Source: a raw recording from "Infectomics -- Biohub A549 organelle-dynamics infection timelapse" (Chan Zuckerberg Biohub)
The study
Live A549 human lung adenocarcinoma cells carrying fluorescent reporters were filmed in 3D on Mantis, a combined label-free and light-sheet microscope, under three conditions: uninfected (no virus or vehicle), dengue virus at MOI 5, and Zika virus at MOI 5. The collection, 81 fields per condition for this marker pair, records cell and organelle dynamics during infection.

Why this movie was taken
It is one of the Zika fields, not chosen for what it shows, and may be uneventful. Left: fluorescence, green = CAAX-mScarlet (plasma membrane), magenta = H2B-IFP (nucleus). Right: label-free phase of the same field, one plane. There are 11 frames, 120 min apart, from 5 to 25 h after infection (taking the archive's 'hours post perturbation' as the first frame); 0.260 µm per pixel. No channel reports which cells are infected. Fluorescence is a projection that may not span the cells' whole depth, shown at gamma 0.7 with fixed contrast; the brightest parts can saturate. Bleaching, drift and focus were not corrected. Cells may move far or be replaced between frames. Fields of one well can overlap, so they are not independent replicates.

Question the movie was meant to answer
What, if anything, changes in the shape, membrane, nuclei, number and label-free appearance of cells in a Zika-exposed well between 5 and 25 h, and would uninfected fields look different?

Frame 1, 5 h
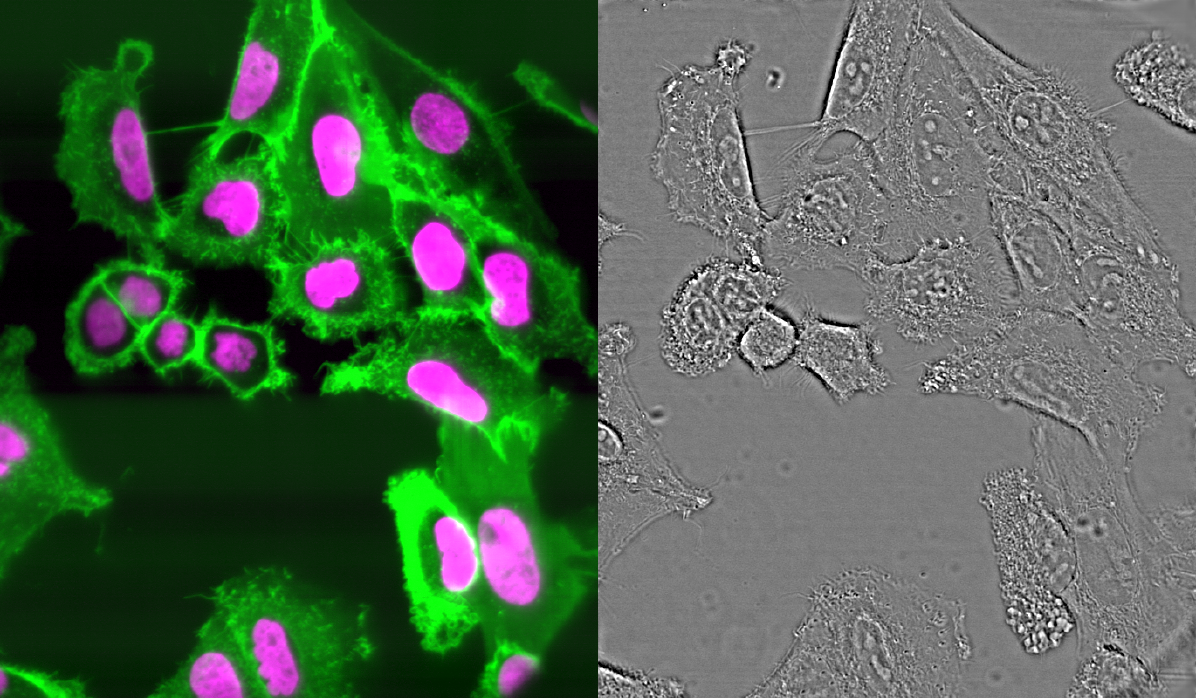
These A549 cells are lung epithelial cancer cells that normally spread flat, touch loosely, migrate and divide roughly once a day. CAAX-mScarlet, held by a lipid anchor, outlines plasma membrane and surface projections; H2B-IFP marks chromatin. Zika virus enters by endocytosis and copies its RNA on remodelled ER membranes in the cytoplasm. From other work, large-scale replication and new virus release usually come later than 5 h, with vacuolation or death later still, so the movie asks whether that burden becomes visible in shape, chromatin or texture.

At 5 h the population is subconfluent and mostly healthy-looking. Most cells are well spread, with short membrane projections, intact oval or lobed nuclei and nucleoli visible in phase; a thin membrane tether links two neighbours. Four compact cells form a small group with smaller, dimmer, clumpier nuclei, each under about 90 µm² where most spread neighbours have 130 µm² or more; two share a straight membrane partition, which suggests recent daughters, although poorly spread or stressed cells could look similar. Across the open space, a separate cell pressed against a neighbour with a large nucleus carries intense CAAX signal and is packed with phase-visible granules or vesicles, possibly stress or membrane accumulation. Neither look identifies infection: there is no viral reporter, and uninfected cultures could contain both.

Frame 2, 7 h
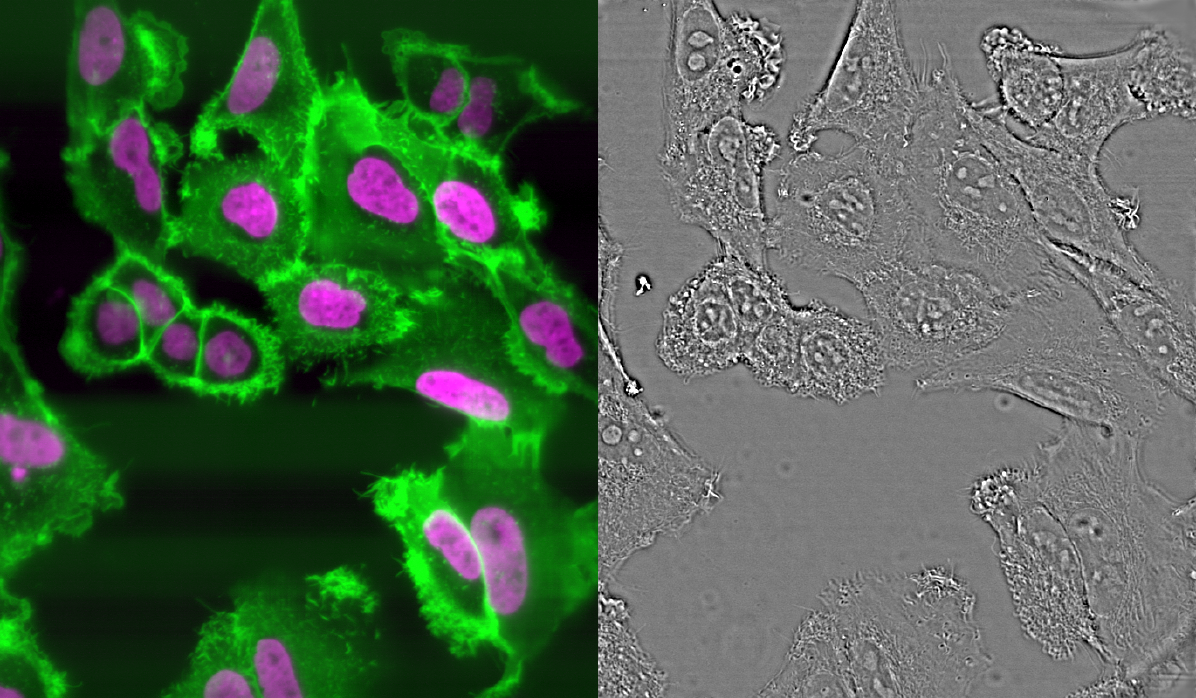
The compact group now looks more like young daughter cells re-entering interphase than dying cells, which strengthens the earlier reading. The two angular cells have broadened and joined along a straight membrane partition like the other pair. Their small, clumpy nuclei have become rounder and smoother, with nucleoli visible in phase, as expected when chromatin decondenses and nucleoli rebuild in early G1. Mitosis itself was not seen.

The CAAX-bright granular cell has also partly recovered: its phase granules are now sparser and concentrated at one end, and its nucleus is intact, so the earlier look was not a one-way path to death. Elsewhere cells migrate and remodel their edges, with ruffles and projections shifting and new cells entering along the top. One nucleus at the left margin has a small H2B-positive body beside it, probably a micronucleus, which is common in cancer lines.

Many nuclei are dimmer, but bleaching or focus could explain that. Nothing here separates Zika exposure from normal growth.

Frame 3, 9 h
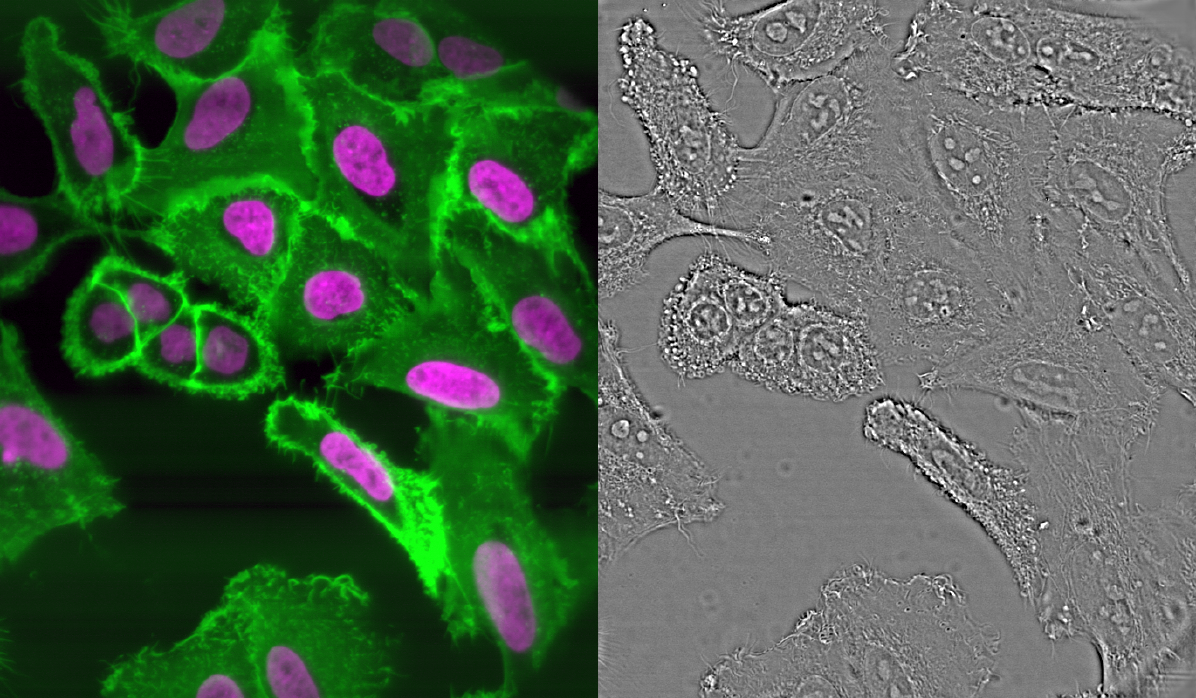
The cells are mainly migrating and spreading, and the CAAX-bright cell now behaves as an active migrator. It has left the side of its large neighbour and crawled roughly 32 µm into open space, with a blunt leading end, an intact nucleus in the middle and a long membrane-rich tail. That polarity probably reflects actin-driven advance at the front and slow detachment at the rear, and it argues further against the cell dying. Above it, cells flatten against one another and close gaps. Two lobed nuclei become smoother ovals, probably as cytoskeletal forces on them shift, though rotation could contribute.

The compact foursome has barely moved or spread. Its nuclei stay small and dim, with almost no gain in area since 7 h and nucleoli still visible, so I would now hold the young-daughter reading more loosely: a tightly adherent small-cell colony also fits.

No mitosis, death, fusion or overt vacuolation is visible. Viral replication could be under way without altering these markers, and uninfected cells would migrate similarly.

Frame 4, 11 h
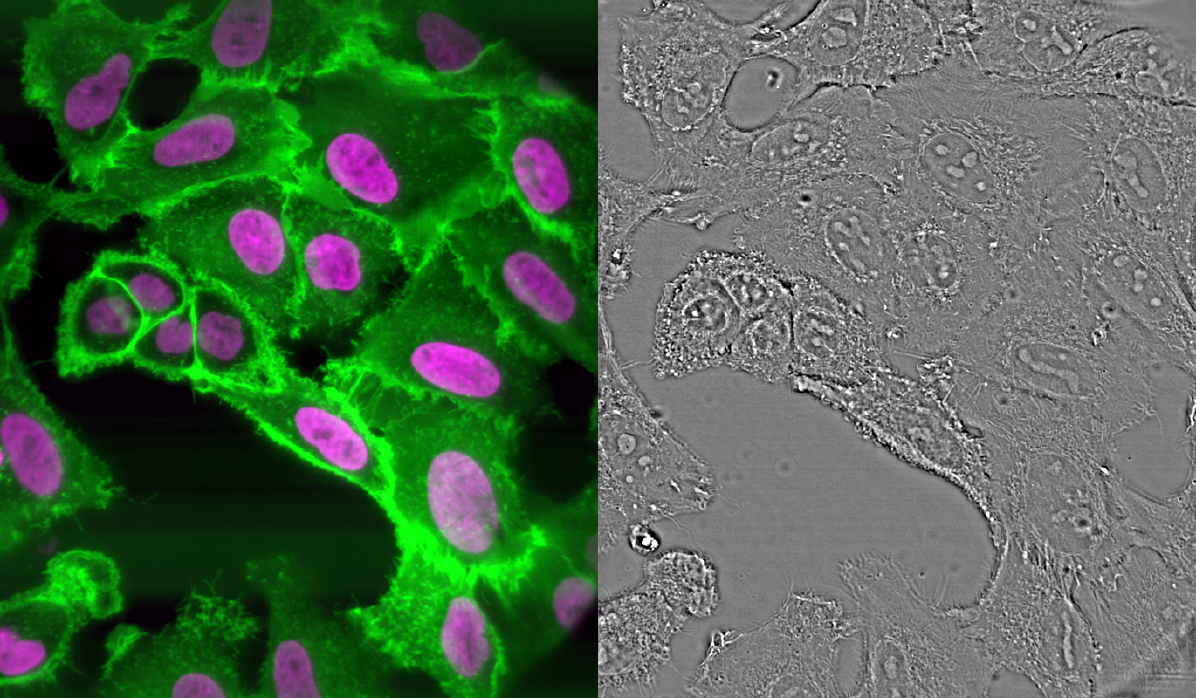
The migrating CAAX-bright cell has met the compact foursome and slowed. Its front now abuts the group, its nucleus has advanced only about 10 µm, against 32 µm over the two hours before, and its body has flattened and lost much of its phase granularity. This fits contact slowing migration while adhesion promotes spreading, and makes lasting injury still less likely. Its CAAX-rich border and its neighbours' form a smooth concave edge along the gap, probably under actomyosin tension, though actin is not labelled.

The faster mover is now its large neighbour, whose nucleus, apparently the same one, has broadened and shifted about 27 µm to come alongside the migrator. That cell was already stretched in this direction, so its nucleus was probably carried forward within it as its rear contracted. Another cell has come in behind it with a heavily ruffled border.

The granular cell at the upper left has also spread and become smoother in phase, so coarse granularity here can come with a narrow, thick shape and need not signal viral damage. The foursome keeps its partitions and small nuclei.

A small refractile body at the left may be debris or a dying-cell fragment, but its origin was not seen. Uninfected cells could do all of this.

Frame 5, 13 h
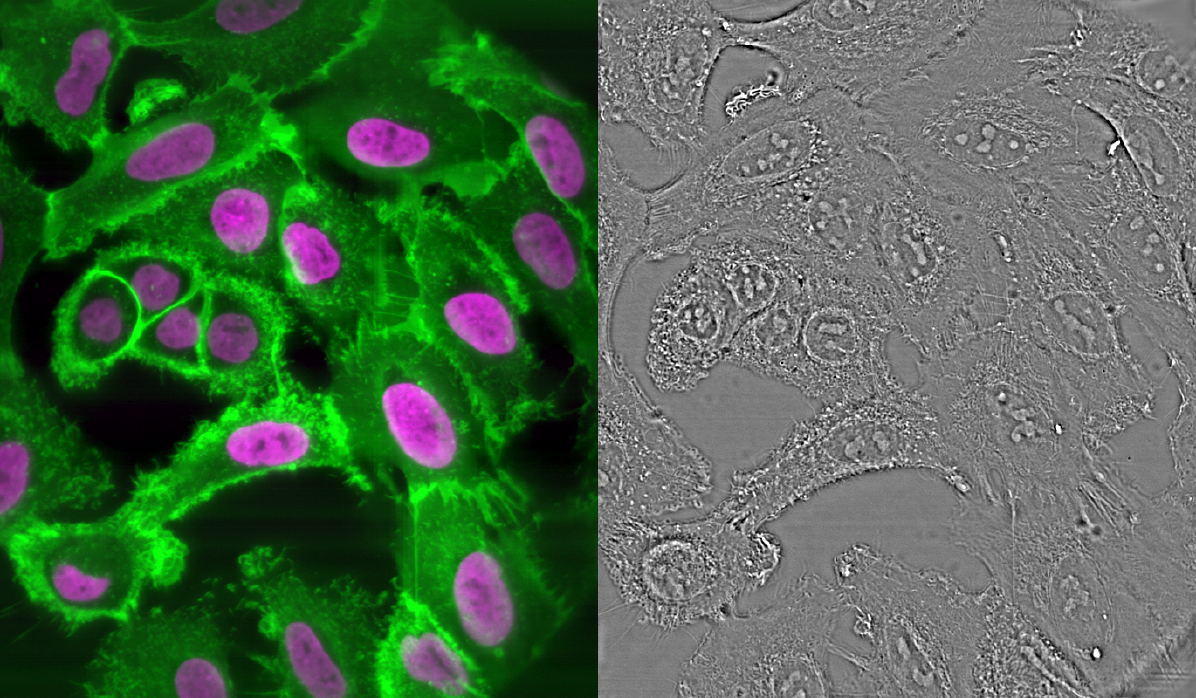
The CAAX-bright migrator is bridging the open space; its slowing beside the foursome was temporary. Its rear has released from the large-cell neighbours, its nucleus has advanced about 17 µm, and its body now reaches the lower-left cell, which has crawled up more than 20 µm to meet it. Their contact splits the gap in two. The large neighbour's nucleus has moved about 22 µm further in behind the migrator. Fresh projections and an arched free edge suggest protrusion balanced by contractile tension.

The compact foursome remains intact, but its leftmost cell now bulges with a rounded partition, probably because cortical tension or pressure differs between neighbours. Its nuclei have begun to enlarge, with a combined area about 20% above 11 h, and nucleoli persist. This fits small cells growing and flattening in interphase, so young daughters become the better reading again, though no mitosis was seen.

The lower-left cell's H2B is wedge-shaped beside a rounder phase outline. Flavivirus-remodelled ER can indent nuclei in other work, but ordinary deformation or incomplete depth in the projection could explain this. It is worth following, not evidence of infection.

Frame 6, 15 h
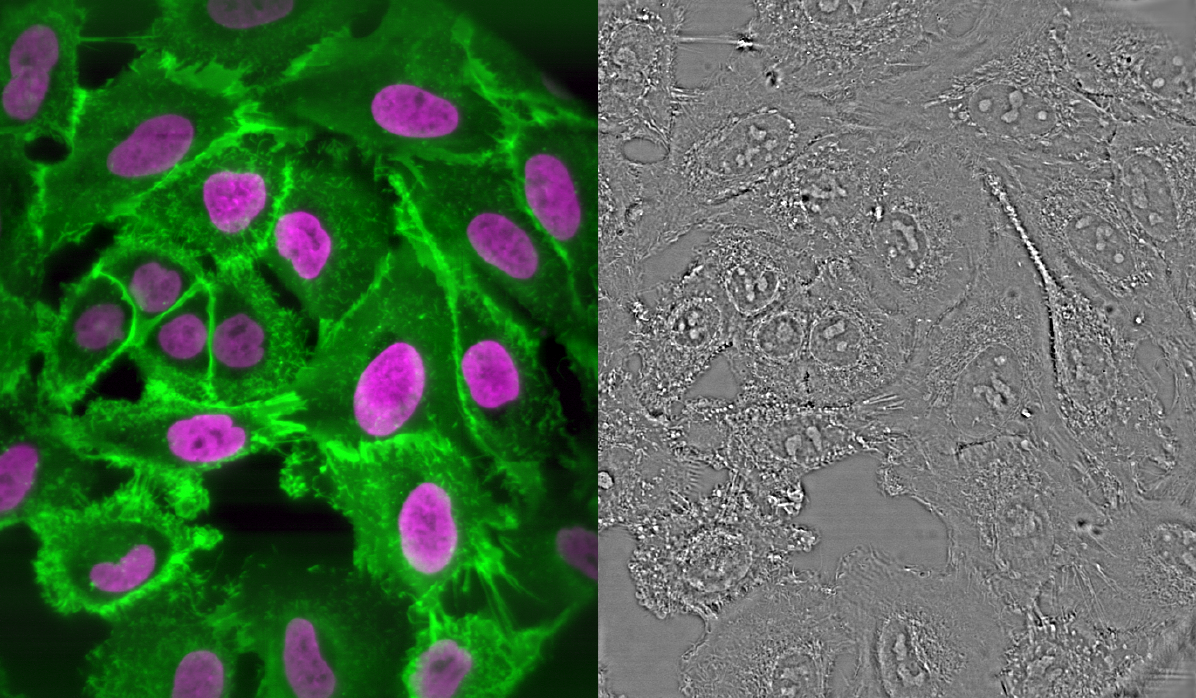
The sheet is closing its gaps by collective rearrangement, and the CAAX-bright migrator has slid about 16 µm beneath the foursome. Its arched free edge is gone, and bundled membrane folds remain at its rear against the large neighbour, probably where adhesions resist withdrawal. The cell below that neighbour has advanced about 23 µm, with a ruffled border and a broad edge facing the gap. To their right, another cell has narrowed and trails a long, phase-dense tail, as expected when the rear releases late.

In the foursome, the bulging partition has relaxed into a nearly straight one, so the 13 h imbalance was reversible, and the four nuclei have gained roughly another 15% in area.

The lower-left cell's nucleus is now a curved bean around a perinuclear zone, and its cytoplasm is coarsely granular. This persisting indentation would fit an ER-based Zika replication compartment pressing inward, but the centrosome–Golgi region or migration forces could do the same. It remains only a candidate, with no mitosis or death visible.

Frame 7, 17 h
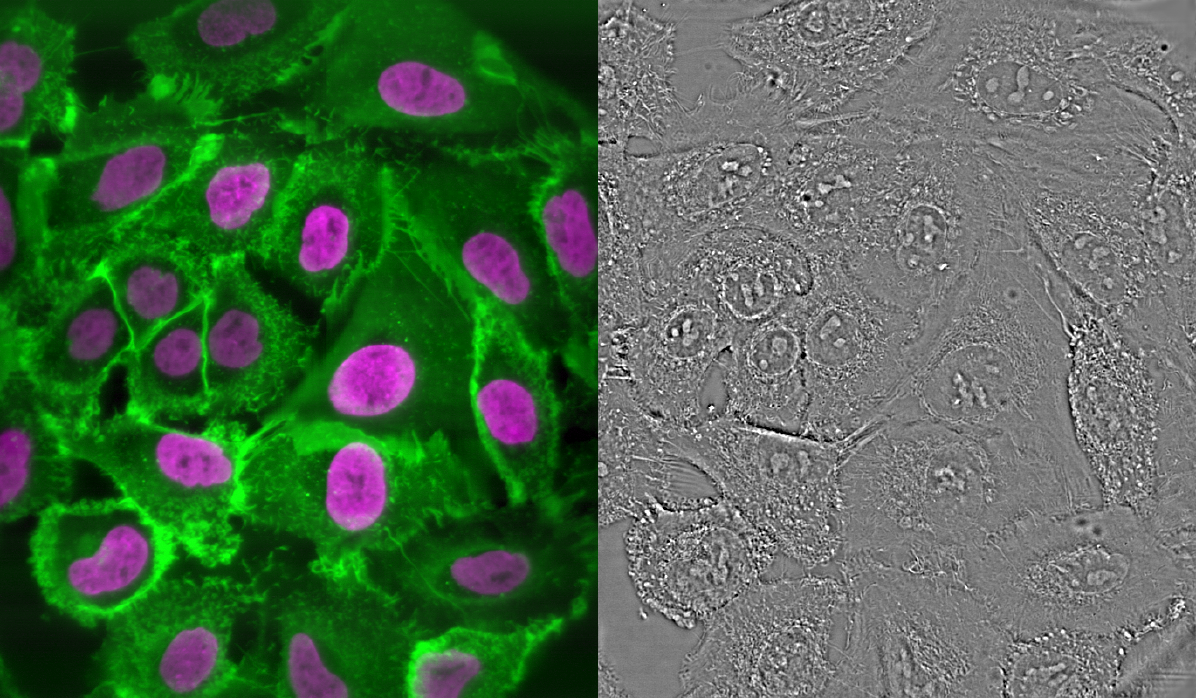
The cells finish closing the central gap mainly by crawling in from its sides. The cell on its right has moved about 22 µm toward the CAAX-bright migrator, whose nucleus shifted only about 7 µm, and they now share a membrane-rich junction. The migrator's taut edge beside the foursome suggests contractile tension. The large nucleus above has turned nearly crosswise, probably as neighbours alter the pull on it. Another cell has moved in from the right margin.

The long-tailed cell has retracted, leaving thin membrane strands along its former path that look like retraction fibres. Its body is now compact and coarsely granular, further evidence that granularity can accompany contraction and thickness.

That weakens granularity as an infection clue in the lower-left cell, which has also rounded behind a smoother, CAAX-rich rim. Its nucleus now fills almost twice the H2B area it did at 15 h, so part of the earlier wedge and bean shapes probably came from incomplete depth in the projection. It is still indented, so a perinuclear replication compartment remains possible, as does ordinary contraction. The foursome persists, and no mitosis or death is visible.

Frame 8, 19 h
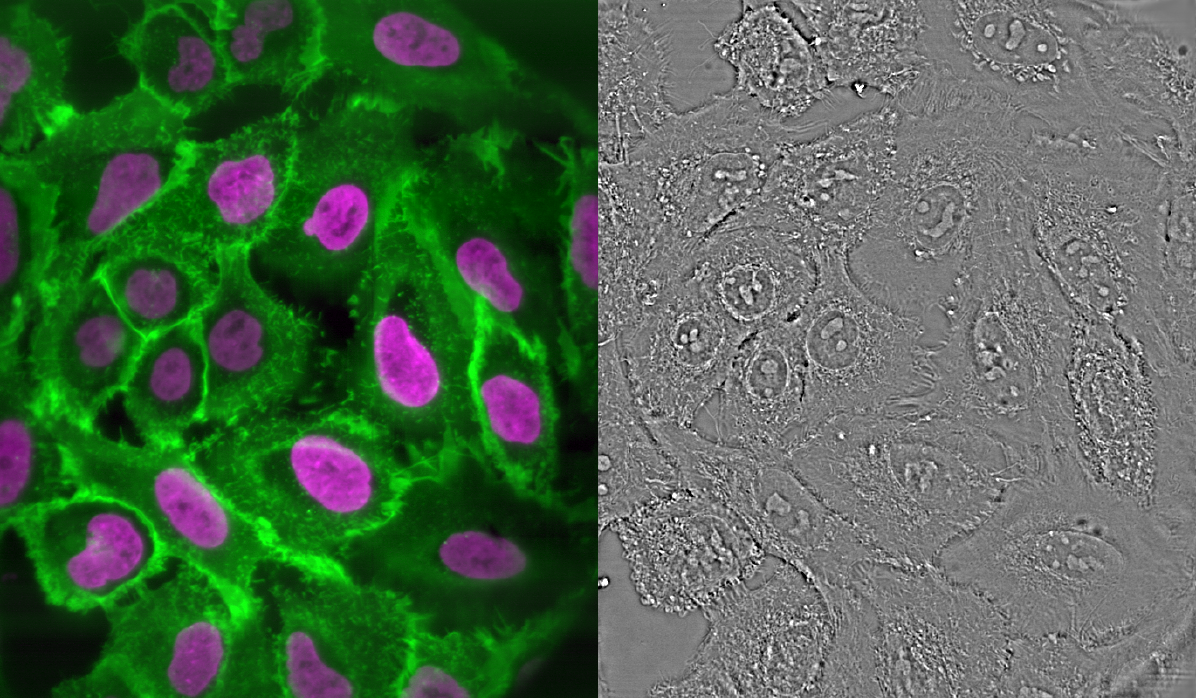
The sheet is being re-sorted rather than sealed: the cell with the large nucleus has withdrawn from the foursome, so the 17 h closure was local. Its nucleus has moved about 9 µm away and become upright and bent, and a new gap ends in an arched CAAX edge, which suggests contraction overcoming adhesion. The migrator's nucleus has slipped about 12 µm down and elongated parallel to the border it shares with its right-hand neighbour. That neighbour has turned and advanced about 7 µm toward the space. The bundled folds there have resolved into a long diagonal border, probably as tension was redistributed.

The lower-left nucleus is more tightly notched, with a CAAX haze in the notch. Golgi or recycling membranes could produce it, and since similar haze overlies two foursome nuclei, it does not point to Zika.

At the top, two granular cells with dim, lobed nuclei share a partition; they may have entered or divided unseen. A nearby nucleus has a new small bud, possibly from a weak lamina or mechanical strain. No death is visible.

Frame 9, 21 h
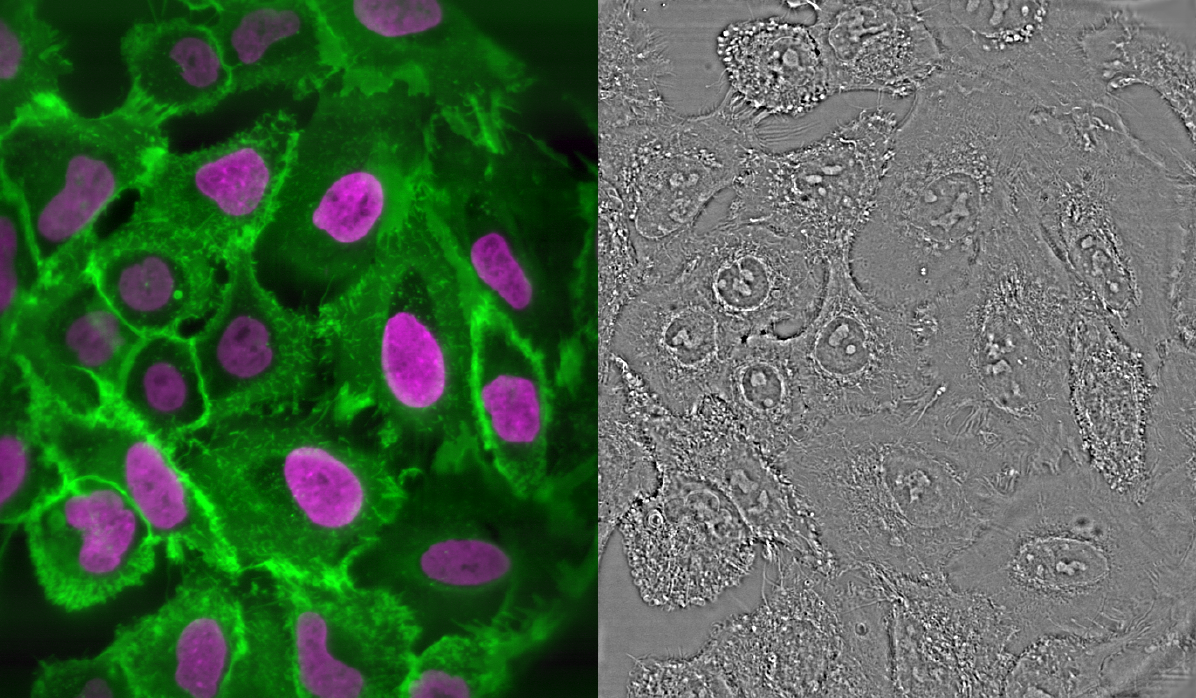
The cells are now pulling apart more than advancing, and the foursome is loosening. Its upper and lower nuclei have separated by about 5 µm, and a small gap has opened where their partitions met, probably because contractile pull exceeded adhesion there. All four nuclei stay interphase-like, with nucleoli.

The migrator has reversed: its nucleus has moved about 11 µm sideways and up, along the border of the lower-left cell, its tail has shortened, and its phase texture has become coarsely granular as the body narrowed. Its right-hand neighbour stays flat and smooth. The lower-left cell has detached from the cell below and holds a fan-shaped margin with radial membrane ridges. Its nucleus is more deeply lobed, so inward pressure persists, and a round, ring-edged vacuole-like body has appeared in phase beside it. Dilated ER or an ordinary endosome could look like this, so the cause is still unresolved.

The large nucleus has straightened into an oval as its cell's ruffled edge reaches back toward the foursome. The 19 h nuclear bud is reduced to a corner, favouring transient deformation or rotation over lasting damage. No death or mitosis is visible, and nothing here is Zika-specific.

